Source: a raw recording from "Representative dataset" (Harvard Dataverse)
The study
The authors use single-molecule FRET to follow the distance between the extracellular GAIN domain and the seven-transmembrane domain of full-length ADGRL3, an adhesion GPCR. Receptors made in HEK293T cells are labelled with Cy3 and Cy5 at two unnatural amino acids (sites inferred as Y795 and A871), extracted in detergent and captured on PEG-coated glass by an anti-GFP antibody.

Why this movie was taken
It is one field from a set of four conditions, wild type or cancer-associated mutant S810L/E811Q, each with or without the synthetic antibody fragment LK1. This is wild type with LK1 (1 uM, presumably present throughout). TIRF; green = Cy3 donor, magenta = Cy5 acceptor, white = both (channels inferred). An isolated spot is usually one receptor; not all carry both dyes. Inferred illumination: donor laser 0-61.8 s (more magenta relative to green means higher FRET), dark 61.8-63.3 s, then direct acceptor excitation, when magenta marks only unbleached Cy5. Each of 251 frames averages 12 raw frames, 0.36 s apart (assuming 30 ms exposures), so faster changes are blurred. Background subtracted; fixed contrast; bright spots clip; no bleed-through or bleach correction; bleaching or blinking also alters spots. Central crop enlarged 2x; scale unknown.

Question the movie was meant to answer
With LK1, what donor and acceptor signals do individual wild-type receptors give, and do they change over time?

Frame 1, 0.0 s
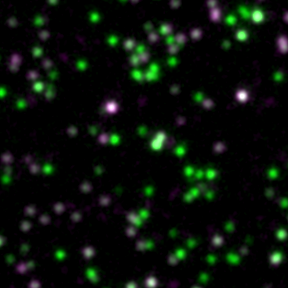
ADGRL3, a latrophilin, is an adhesion GPCR that binds partners on neighbouring cells at synapses. Its GAIN domain normally cleaves itself, but the two fragments stay bound, with the tethered agonist buried inside GAIN. Known activation routes include exposure of that peptide; GAIN may also influence the seven-transmembrane domain (7TM) simply by changing its position against it. The experiment probes the second idea: a dye on GAIN and another on the 7TM report how closely the two domains sit while LK1 is present. Here the receptors are out of the membrane, in detergent and tethered to glass, so partner cells and pulling forces are absent.

At the start, the receptors already give mixed signals. Many spots emit almost only Cy3, many others emit both dyes, and a few are dominated by Cy5. The two-dye spots fit receptors whose GAIN and 7TM sit close enough for substantial energy transfer. The spread of ratios suggests more than one arrangement, although variable labelling could contribute. Cy3-only spots may be extended receptors or receptors lacking active Cy5; later direct Cy5 excitation can help separate these. The few very bright or elongated spots are probably several receptors together. One frame cannot show whether any receptor switches conformation.

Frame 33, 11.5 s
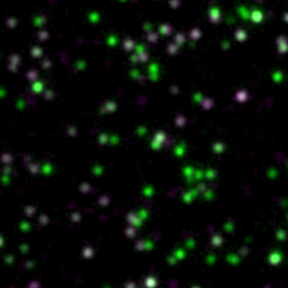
Individual receptors now change signal, and some changes reverse, so GAIN probably shifts against the 7TM even with LK1 present. One receptor in the upper cluster jumps from mixed to Cy5-dominated at 5.8 s and is mixed again by 6.5 s; one at upper left does much the same at 5.4-5.8 s. In both, Cy5 rises as Cy3 falls, which fits GAIN briefly moving closer and is hard to explain by bleaching. Left of centre, a Cy5-rich receptor beside a Cy3-only neighbour becomes mostly Cy3 at about 9 s, then regains some Cy5. This could be separation into an intermediate arrangement, but Cy5 blinking is also possible.

At upper right, one of two overlapping receptors beside the brightest pair brightens in Cy3 as Cy5 falls between 9 and 10.4 s, and one at lower left turns Cy3-dominated at 8.6 s. Neither has recovered by 11.5 s, so lasting separation and Cy5 loss fit equally well. Most other receptors hold their ratio, suggesting arrangements that last many seconds. Several Cy3-only spots disappear, probably by donor bleaching or detachment. The very bright central-left spot loses about half of both signals between 8 and 10 s, as expected if one of several labelled receptors lost its donor.

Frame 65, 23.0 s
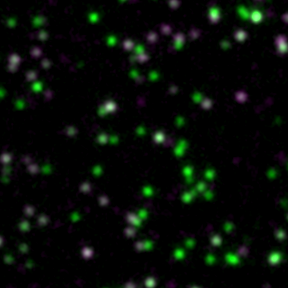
Wild-type receptors with LK1 keep switching, and some reversals go toward Cy5, strengthening the case that GAIN moves against the 7TM. A bright receptor at upper right stays mixed until 16.6 s, is Cy5-dominated for less than a second near 17 s, is Cy3-rich until about 20.5 s, and is then mixed again. At the jump Cy5 doubles while Cy3 halves, as expected if GAIN approaches the 7TM and moves away; bleaching cannot undo itself. A receptor at upper left makes a similar brief jump at 14.4 s. A dimmer one below it is Cy5-rich from 17 to 20.5 s and mixed near 21 s, but its total light also flickers and is fading by 23 s, so its dyes contribute.

The lower-left receptor that had turned Cy3-dominated regains Cy5 by 13.7 s, so its Cy5 had not bleached. The Cy5-rich receptor right of centre shifts toward Cy3 at 12.6 s. Its return to Cy5-rich at 17 s is a loss of Cy3 with Cy5 flat, so a second receptor losing its donor explains it better than GAIN approaching.

Three mixed receptors, including one just above centre, turn Cy3-only by 21-23 s as Cy3 brightens, probably by Cy5 bleaching, though lasting separation is possible. Several spots vanish outright, consistent with donor bleaching or detachment.

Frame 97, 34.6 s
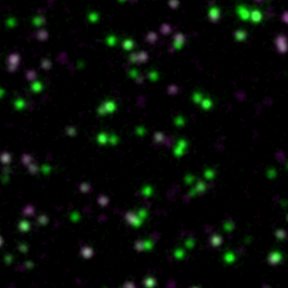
Individual wild-type receptors are still changing GAIN-7TM spacing in both directions, while dye loss steadily removes others from view. In the upper cluster, one receptor moves from mixed to higher transfer at about 23.5 s, peaks near 24.8 s and stays high until 28.4 s, then turns Cy3-rich in steps at 29 and 34 s. GAIN probably moved closer and then retreated; some Cy5 emission remains, so complete Cy5 bleaching does not explain the end. The bright central-left receptor flips to Cy5-dominated several times between 25.6 and 30 s, for up to about 1.4 s each, with Cy3 and Cy5 changing oppositely, before turning Cy3-rich at 34.2 s. At lower left, a mixed receptor becomes Cy5-rich at 33 s. At the right edge, the lower receptor of a touching pair shifts from Cy3-rich to Cy5-rich after about 29 s, but its Cy5 hardly rises, so loss of an overlapping Cy3-only receptor could mimic this.

Right of centre, the mixed receptor beside a Cy3-only neighbour becomes brightly Cy3-only by 24.8 s and stays so, as expected if Cy5 bleaches or GAIN moves far away. The nearby Cy5-rich receptor holds high transfer through 32.8 s, then nearly vanishes, probably by donor loss. Cy3-only members of the lower-right group drop out one by one. Two other Cy3-only receptors brighten abruptly near 26.5 s without Cy5, so donor brightness alone can change.

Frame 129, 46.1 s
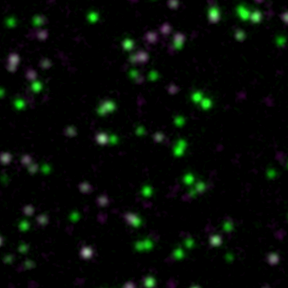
Wild-type receptors with LK1 still shift between GAIN-7TM arrangements late in the donor period, and the clearest shifts are temporary. The lower-left receptor that became Cy5-rich at 33 s returns to mixed by 36.4 s. For about 3.5 s its Cy5 was up and its Cy3 down, and both then settle at their earlier levels, the cleanest sign so far that GAIN approached the 7TM and retreated. In the lower-right group, one receptor shows higher transfer at 38.5 s for a single averaged frame. The lower receptor of the right-edge pair turns Cy3-rich at about 39 s, is Cy5-rich again at 40 s and vanishes by 41 s. That reversal weakens the idea that its earlier change was only a neighbour's loss.

The bright receptor left of centre, Cy3-rich at 34.6 s, had lost Cy5 for only about a second. It regains Cy5 by 35.6 s and stays mixed, as it was before the dip. A brief Cy5 dark state explains this as well as GAIN separating.

Other shifts may only be dye loss. The remaining receptor of the right-edge pair turns Cy3-only by 44.3 s, as does a mixed one below centre at about 44.6 s, both consistent with Cy5 bleaching. Near the lower-right corner, a flickering Cy3-rich component vanishes and leaves a mixed receptor, mimicking a FRET gain.

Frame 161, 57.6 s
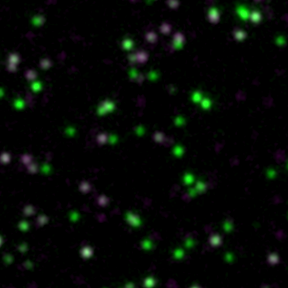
Wild-type receptors with LK1 keep showing reversible signal changes almost to the end of the donor period. At upper right, the receptor below the bright pair is Cy3-rich from about 48.6 to 53.6 s, clearly mixed from 54.4 to 55.8 s, and Cy3-rich again by 56.5 s. Cy3 falls while Cy5 rises and then both reverse, which fits GAIN approaching for under two seconds. A receptor at the top edge jumps to higher transfer for under a second at 52.2 and 56.5 s, and one below and left of centre does so at 47.5 s; a simple Cy5 dark state would lower Cy5, not raise it. The right-hand receptor of the bright pair loses nearly all Cy5 from 51.8 to 54.7 s and regains it, which Cy5 blinking explains as well as GAIN retreating.

The bright receptor left of centre becomes Cy5-rich at 49-50 s and remains so, but dimmer. Cy3 falls by about two thirds while Cy5 hardly changes, so loss of a second receptor's Cy3 is likelier than GAIN moving closer.

In the lower-right group, a Cy3-only receptor roughly triples from 49.7 to 51.1 s, and one below it is bright from 48.2 to 55.8 s and then dims. Neither changes in Cy5, so this is probably dye photophysics. Mixed receptors at left and below centre turn Cy3-rich by 52.6 and 55.8 s, consistent with Cy5 bleaching. Several Cy3-only spots vanish.

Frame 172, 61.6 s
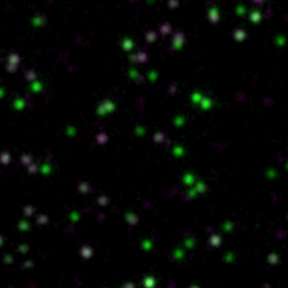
Wild-type receptors with LK1 show few convincing changes in GAIN-7TM spacing as donor excitation ends. At far left, a mixed receptor turns slightly Cy5-rich at 57.6-58.3 s and is mixed again by 58.7 s. Cy3 and Cy5 move oppositely, so GAIN may have approached for about a second, but the change is small. The Cy5-rich receptor left of centre, already variable near 10 s, now holds its ratio. Its Cy3-only neighbour vanishes by about 59 s, which can make it look more Cy5-rich without any movement. At upper right, the receptor below the bright pair keeps flickering in Cy5 while Cy3 stays high, which looks more like Cy5 blinking than GAIN motion.

Below centre, one end of an elongated group goes from bright Cy3 to dimmer and mixed by 58 s. Cy3 drops by more than half while Cy5 does not rise, so loss of an overlapping Cy3-only receptor explains this better than GAIN approaching.

The elongated Cy3 signal at upper right loses one of its two members in a single step by 59 s, probably by donor bleaching. A mixed receptor at upper left loses both signals by 61.6 s, as expected if its donor bleached or the receptor detached; direct Cy5 excitation can test this. The shared dimming at 61.6 s is probably the laser switching off.

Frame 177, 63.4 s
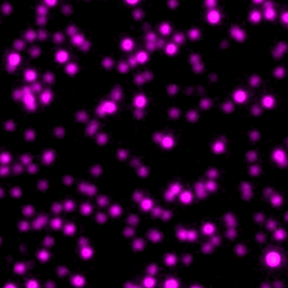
The receptors are no longer reporting GAIN-7TM spacing. With Cy5 excited directly after the dark gap, each signal shows only where a working acceptor survives, so the sudden brightening comes from the laser change, not from GAIN moving.

The test supports the FRET reading. Of 33 receptors still mixed late in the donor period, 28 have Cy5 at their position, including the variable Cy5-rich one left of centre. Of 28 late Cy3-only or strongly Cy3-rich receptors, only three do, so missing or bleached acceptor explains most of them better than extension. Those three, at upper left, lower left and right of centre, coincide closely with Cy5 and were mixed earlier. They are the best candidates for a widely separated GAIN, although a dark Cy5 that has recovered is possible.

Earlier Cy5 losses divide. The receptor just above centre and one at left have no Cy5, as bleaching predicts. The one below centre that turned Cy3-only at about 44.6 s has Cy5 there again, so a dark state or separation is likely. The upper-left receptor lost just before the gap has no Cy5, so it probably detached.

About two thirds of Cy5 spots never showed Cy3, so most of these probably lacked a working donor from the start. The brightest, at lower right, probably carries several Cy5 dyes.

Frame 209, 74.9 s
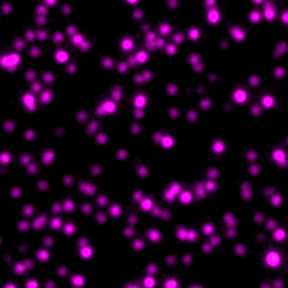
Direct excitation continues to report acceptor survival, not GAIN-7TM spacing, so this stretch is a check on how often Cy5 changes by itself. About four fifths of the Cy5 signals hold their level for the whole 11 s; the rest step up, step down or flicker. Most steady mixed ratios therefore need no special dye explanation, but multi-second Cy5 changes are common enough to rival many of the earlier Cy5 losses and returns.

A Cy5 signal left of centre doubles at about 65 s, holds to 72 s and drops back by 73 s, as if one Cy5 left and re-entered a dark state. At the far upper left, a strong Cy5 signal appears at about 70.2 s, a dark dye recovering or a newly captured receptor. At far left, another fades at about 70.6 s. In the chain of receptors below and right of centre, one begins to flicker from about 71 s.

Several other signals at left vanish, probably by bleaching. Some, including two at upper left around 72-73 s, fall to about half and stay there, fitting two Cy5 dyes on one receptor or two receptors close together. None of these changes would raise a receptor's Cy5 at the expense of Cy3, so the brief high-transfer jumps seen earlier are less easily explained this way.

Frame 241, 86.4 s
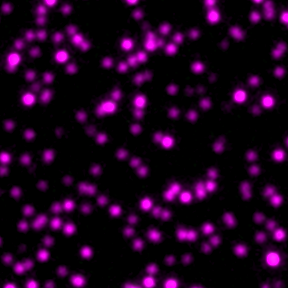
Cy5 on these receptors is now clearly blinking under direct excitation, on the same seconds scale as many of the earlier ratio changes. In the chain of receptors below and right of centre, one nearly disappears at 76.7 s and is steady again after about 79 s. In a close pair below it, the right-hand receptor dims at 78.8-80.6 s, recovers, then dims and recovers again. At upper right, the Cy5 below the formerly bright Cy3 receptor drops to less than half at 79.2 s and flickers until about 86 s. At the far left, Cy5 returns at 78.5 s where it had faded at 70.6 s, so a dark state can last about 8 s. One mixed receptor at left begins to flicker at 82 s.

No energy transfer is being read here, so GAIN motion is not needed to explain these changes. In other smFRET work, too, an acceptor's dark state can look like an unbound partner (PMC7335206). Earlier brief switches to Cy3-only could therefore be Cy5 dark states, although blinking rates may differ between lasers. Mixed-to-Cy5-rich reversals remain better evidence for GAIN approaching the 7TM, though blinks shorter than one averaged frame could mimic them.

Other losses persist, probably by bleaching: a bright spot right of centre drops in one step by 76.7 s. The strong signal that appeared at the far upper left at 70.2 s is lost by 82.4 s.

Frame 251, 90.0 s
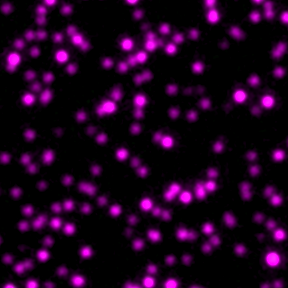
The receptors still report only Cy5 survival, and the acceptors keep changing one dye at a time while most stay steady. A receptor just left of centre roughly doubles its Cy5 at about 88 s and holds it, probably a second Cy5 on that receptor leaving a dark state, or another receptor landing beside it. At the left edge, a bright receptor falls to about half by 88.9 s, as if one of two dyes bleached, and two others lose Cy5 by 87-88 s. Beside them, the receptor that began to flicker at 82 s is still going dark and returning: mostly lit from 87.5 to 88.6 s, nearly gone at 89.3 s and back by 90 s. It was mixed throughout the donor period, when its Cy5 also dipped briefly with little change in Cy3, so those dips were probably Cy5 blinking too.

As the recording ends, wild-type receptors with LK1 have shown a range of Cy3/Cy5 ratios, some changing reversibly over seconds. GAIN probably does move against the 7TM, but blinking, bleaching and overlap leave many single changes ambiguous. Whether LK1 alters this motion needs the field without it.

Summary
ADGRL3 is an adhesion GPCR whose GAIN domain holds a hidden tethered agonist and sits above its 7TM. With dyes on both domains, each receptor reports their spacing while donor excitation lasts. At 0 s, wild-type receptors with LK1 ranged from Cy3-only (43 of 105) through mixed (56) to Cy5-rich (6). Many mixed receptors held their ratio for tens of seconds, while others switched. Changes toward Cy5 were mostly brief, from under a second (5.8 s in the upper cluster, 17 s at upper right) to several seconds (33-36 s at lower left, 23.5-28.4 s in the upper cluster). Cy5 rose as Cy3 fell and usually reversed, so GAIN probably approaches the 7TM and retreats. Donors and acceptors were also lost throughout, and some Cy3-only donors changed brightness by themselves.

From 63.4 s, direct excitation reported only surviving Cy5. It found acceptors on 28 of 33 late mixed receptors but only 3 of 28 late Cy3-only or strongly Cy3-rich ones. About four fifths of Cy5 signals stayed steady over the first 11 s, but others blinked for up to about 8 s, weakening the case for GAIN motion in Cy5 losses.

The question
Partly answered. Individual receptors give Cy3-only, mixed and Cy5-rich signals, and many stay constant for the whole donor period. Some do change. The clearest is a receptor at lower left that is mixed, Cy5-rich from 33 to 36 s, then back at its former levels. The receptor left of centre is Cy5-rich at 0 s, mostly Cy3 at 10-22 s and Cy5-rich again from 50 s, with Cy5 surviving at 74.9 s; but it was brighter in both dyes from about 26 to 48 s, so a second dye or receptor is involved. Fully Cy3-only episodes may be Cy5 dark states. One field without LK1 also shows all three signals and reversible changes, in 6 of 53 mixed receptors against 16 of 52 here. GAIN motion therefore does not appear to require LK1. With one field each and different donor periods (51 and 62 s), the difference is only a lead. State spacings, rates and fractions need corrected traces from many fields.

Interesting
1. Three receptors that turned Cy3-rich kept their acceptor: at upper left, at lower left, and the one right of centre that is Cy3-only from 24.8 s. Cy5 lies within a fraction of a spot width of each, so chance overlap is unlikely. The lower-left one still emits more Cy5 than leakage from Cy3 and direct excitation predict, as expected of a live acceptor far away. GAIN may stay extended for tens of seconds. Confidence: moderate for lower left, low to moderate for the others, given dark states. Test: alternate donor and acceptor excitation throughout.

2. Receptors keep different ratios side by side, with few sharing the same switching behaviour. GAIN may have slowly exchanging arrangements, or receptors may differ in cleavage, glycosylation or LK1 binding. Confidence: moderate for the heterogeneity, low for its cause. Test: use cleavage-deficient or deglycosylated receptors and labelled LK1.

3. Fewer receptors start Cy5-rich here (6 of 107) than in the field without LK1 (17 of 100), scored the same way. LK1 may favour a wider GAIN-7TM arrangement. Confidence: low, from one field each. Test: pool corrected transfer histograms from replicate fields with and without LK1.

